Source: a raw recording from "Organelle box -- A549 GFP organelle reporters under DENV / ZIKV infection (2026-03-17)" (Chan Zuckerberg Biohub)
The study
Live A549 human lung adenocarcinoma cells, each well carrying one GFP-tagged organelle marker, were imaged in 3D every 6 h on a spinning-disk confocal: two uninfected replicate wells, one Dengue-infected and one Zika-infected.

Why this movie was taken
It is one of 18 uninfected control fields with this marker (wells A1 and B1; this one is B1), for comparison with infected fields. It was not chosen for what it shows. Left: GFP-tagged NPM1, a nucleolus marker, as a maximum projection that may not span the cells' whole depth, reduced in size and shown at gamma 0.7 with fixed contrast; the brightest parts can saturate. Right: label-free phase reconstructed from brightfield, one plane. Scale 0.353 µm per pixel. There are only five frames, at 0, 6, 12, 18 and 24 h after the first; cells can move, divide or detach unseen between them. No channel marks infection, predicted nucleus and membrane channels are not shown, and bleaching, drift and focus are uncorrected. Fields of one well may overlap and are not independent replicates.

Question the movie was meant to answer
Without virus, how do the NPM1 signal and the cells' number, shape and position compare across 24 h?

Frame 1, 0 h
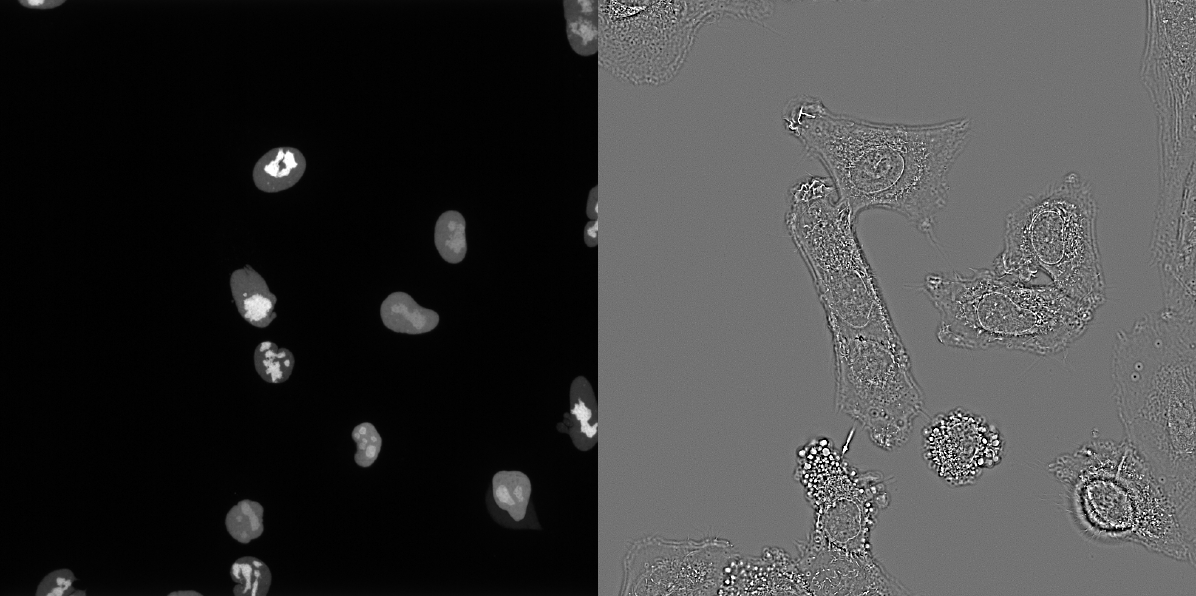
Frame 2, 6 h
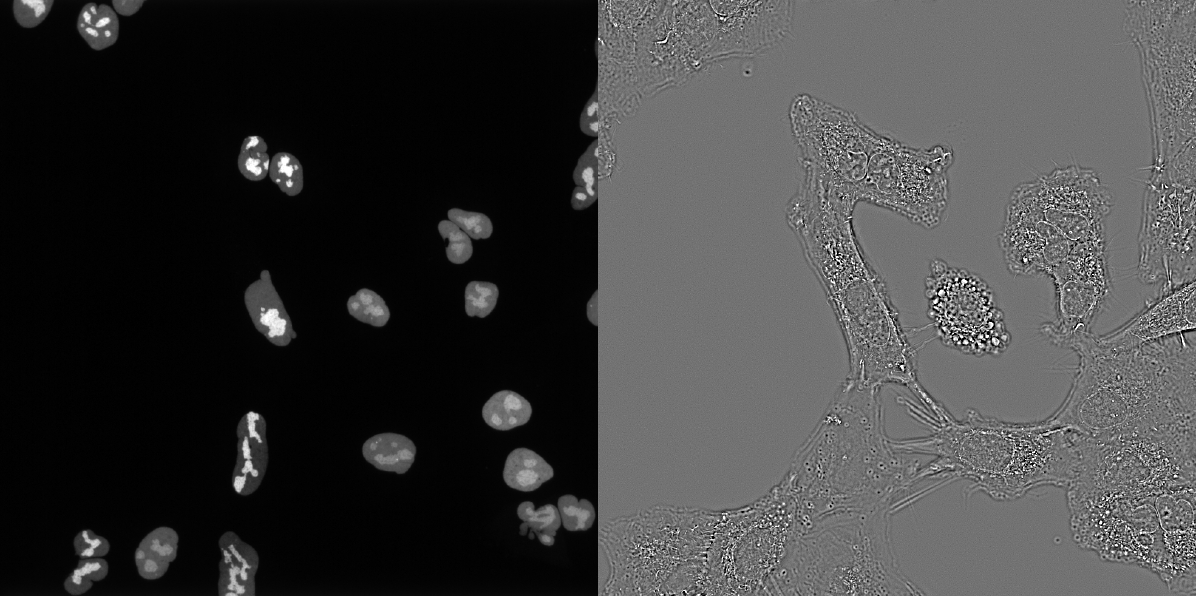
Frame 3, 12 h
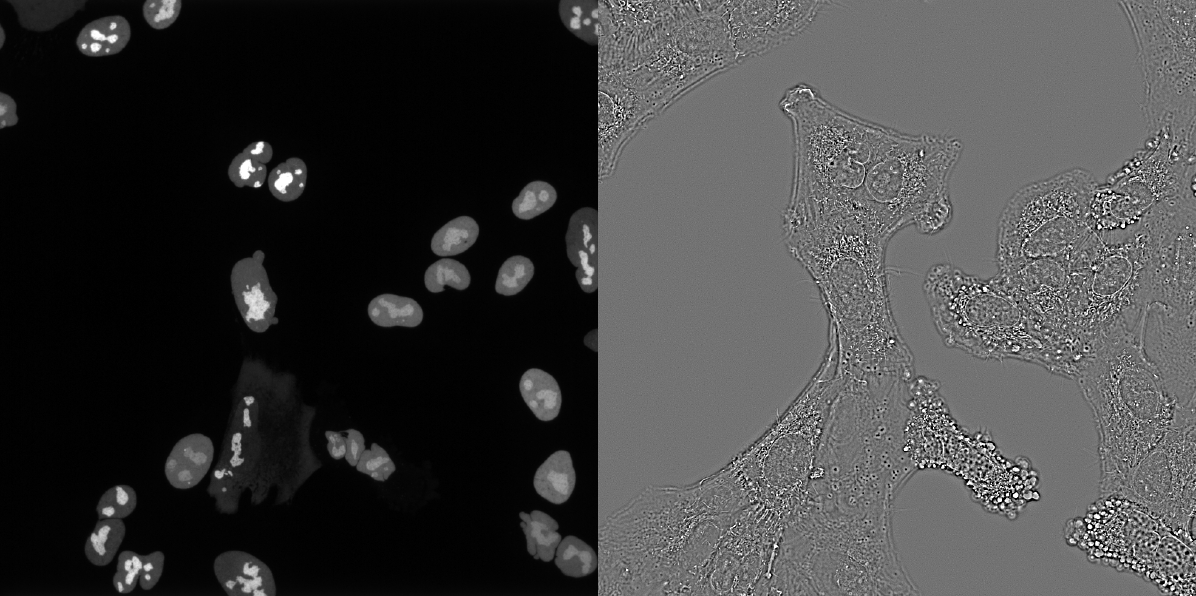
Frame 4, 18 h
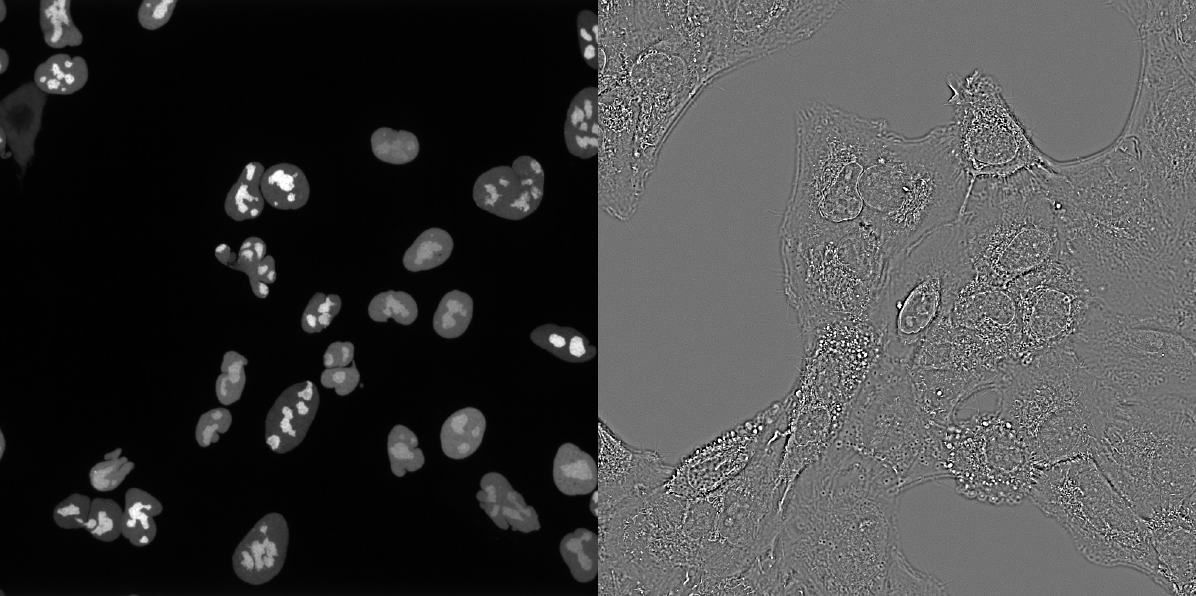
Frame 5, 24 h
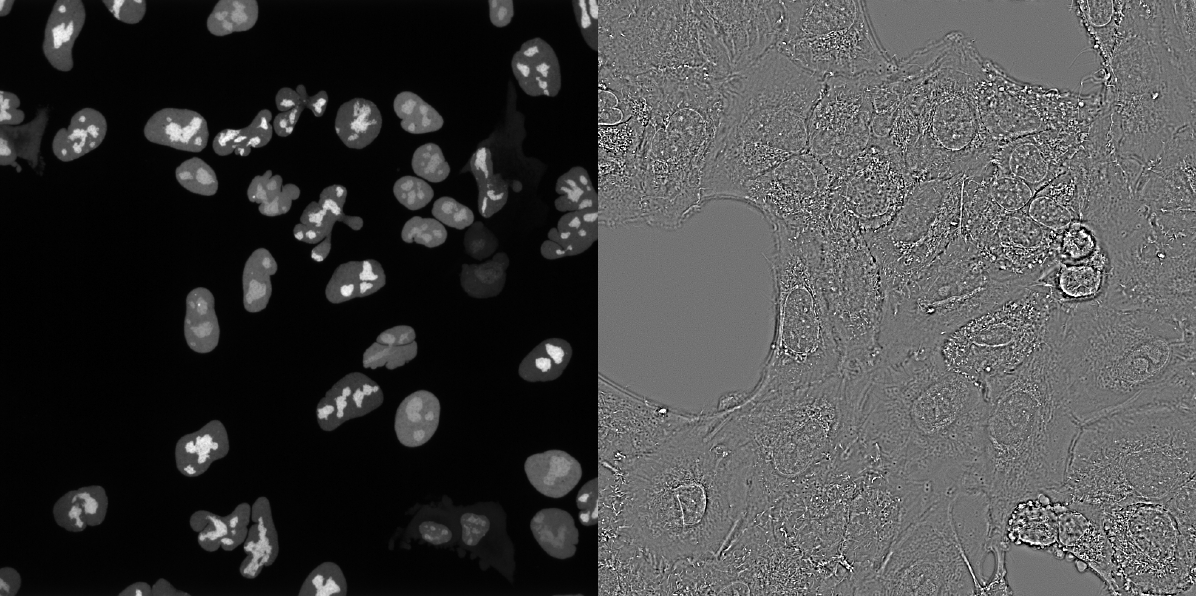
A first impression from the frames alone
A cell loses nuclear confinement of NPM1 while keeping its nucleoli, then probably regains it. Seen: at 6 h an elongated nucleus holds strung-out nucleoli. At 12 h a similar string sits in a flat cell whose whole cytoplasm contains faint NPM1 and whose nuclear edge is not distinct. At 18 and 24 h a nearby oval nucleus with a similar string has dark surrounding cytoplasm. Earlier notes found similar total NPM1 before, during and after. Known: interphase envelopes can rupture and be repaired, and mitosis normally disperses nucleolar NPM1. Inference: one episode of rupture, resealing and reimport in an uninfected cell. Cytoplasmic NPM1 is therefore not specific to virus, and a cell can survive losing most of its nuclear-cytoplasmic NPM1 difference. The match across 6 h gaps is uncertain.

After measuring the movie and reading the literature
A flat cell's nucleus leaks, then likely reseals
In one cell of an uninfected lung cancer culture, roughly half of the nuclear protein NPM1 was in the cytoplasm at a single time point, and six hours later one nucleus close by held a similar total with none outside it, as expected if a leaking nucleus had resealed, though the cell was not watched in between.

The tests that would settle this cannot be run here: there is no envelope marker, NLS reporter or death dye, and frames are 6 h apart. Neither of two similar candidates in the five other movies gave a clean repeat. The claim rests on one cell.

In that cell, at 6 h an elongated nucleus holds a string of nucleoli, with nucleoplasm at 0.10 and cytoplasm near zero. At 12 h nucleoplasm is 0.043 and the cell's margins are level with it or a little above (0.036-0.060), with 0.014 over the centre. At 18 h, about 20 µm away, a single oval nucleus with a similar string is at 0.105 with dark cytoplasm, and one remains at 24 h.

The summed signal is 595, 570, 604 and 545; a non-leaking neighbour varies by about 9%. This suggests that NPM1 moved rather than being lost and remade. The sum comes from a maximum projection at display gamma, so it is approximate and can under-count thick regions. Projection could blur whether nucleolar fragments lie outside the nucleus, but it could not create signal across one sharply outlined cell while its neighbours stay dark.

Three points weaken the first report. A nuclear edge is still visible, with about threefold retention over the central cytoplasm. Nucleoli are not simply kept: their signal falls from 462 to about 255, then returns to 416, although part of the fall is a threshold effect. And recovery of this same cell is inferred, from similar phase vesicles, position and total.

Mitosis is the main rival. A mitotic-looking cell in A1 has no nucleoli and a dark centre, whereas this cell is flat with bright nucleoli and leaves one nucleus with the full total. Loss of the barrier in interphase is the best reading, at about 75%, and recovery about 70%.

Cytoplasmic NPM1 appears in all five other movies, uninfected and infected, without being sorted into rupture, division and death. So in these fields it is not by itself evidence of virus. In the A1 candidate the total fails to match (316, 430), the Zika candidate has two possible successors, and one left-edge cell stays cytoplasmic for two frames.

No paper accompanies the record. The nearest paper opened, PMC4962089, describes spontaneous rupture and recovery over minutes to hours in lamin-deficient cells. This is a new case of a known kind. Only the draining and refilling of nucleolar NPM1 was not found in print, and one cell cannot establish it.

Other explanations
1. Mitotic entry, exit or aborted mitosis (about 12-15%). For: NPM1 normally disperses in mitosis and the nucleoli here have lost signal. Against: the one clearly mitotic-looking comparison cell (A1 field 5, 18 h, x503 y395) has uniform GFP, a dark central region and no nucleoli; just-divided cells look like pairs with small grainy nuclei. The target is flat with bright nucleoli and leaves one nucleus with the full total. Slippage is not excluded.
2. Different cell at 18 h, the leaking one having died or left (about 15-20%, overlapping with the others because it concerns identity). For: field is filling, 23 to 26 nuclei; nuclei of similar dimness exist. Against: matching total and nucleoplasm, similar vesicles, no debris seen.
3. NPM1 export under stress without rupture (about 5-8%). NPM1 is known to shuttle (abstract, PMC11312075). Against: neighbours unaffected in the same frame; cytoplasm not consistently above nucleoplasm.
4. Projection, focus, overlap or display artefact (under 2%). Signal fills a sharp cell outline with notches.
5. Dying or permeable cell (about 3%). Signal retained, cell flat; no dye to test it.

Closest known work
Nearest opened: PMC4962089 (passages). Same: spontaneous interphase rupture with recovery, half-time 54±44 min with fast (13 min) and slow (67 min) classes, and nuclear contraction after severe ruptures. Differs: lamin A/C-deficient mouse and human cells, NLS reporter rather than NPM1, fine time steps.

PMC10933478 (opened, passages): ruptures typically repaired within minutes with limited effect on viability; U2OS with lamin B1 knockdown, GFP-NLS.

PMC13761373 (opened, passages): blebs and ruptures in MEF and HT1080, including wild type; repair about 10-15 min.

PMC3342953 (Vargas 2012, transient rupturing in interphase of human cancer cells): tried, not in the collection; title only.

PMC8657813, PMC7529418, PMC12583611 (abstracts only): rupture and repair, spontaneous rupture, confined migration.

Left as new: only that NPM1, including part of the nucleolar pool, appears as cargo in an unperturbed A549 cell; not found in a limited search.

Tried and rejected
- 'Nucleoli kept': only partly, 462 to about 255, partly a threshold effect.
- 'Nuclear edge not distinct': only partly true.
- 'Losing most of the nuclear-cytoplasmic difference': true against thick margins, not against the centre, where about 3-fold remains.
- Phase registration for drift gave meaningless shifts; not used.
- First 24 h box clipped the nucleus (290); redone as 545.
- Automatic leak detector includes bottom-edge haze and dividing cells; not used as a rupture rate. It also misses faint leaks seen by eye at 0 and 6 h in the main movie.
- A1 field 5: total 316 then 430, conservation fails.
- Zika field 4: ambiguous successor.
- Left-edge cell, cytoplasmic at 18 and 24 h: no recovery seen.

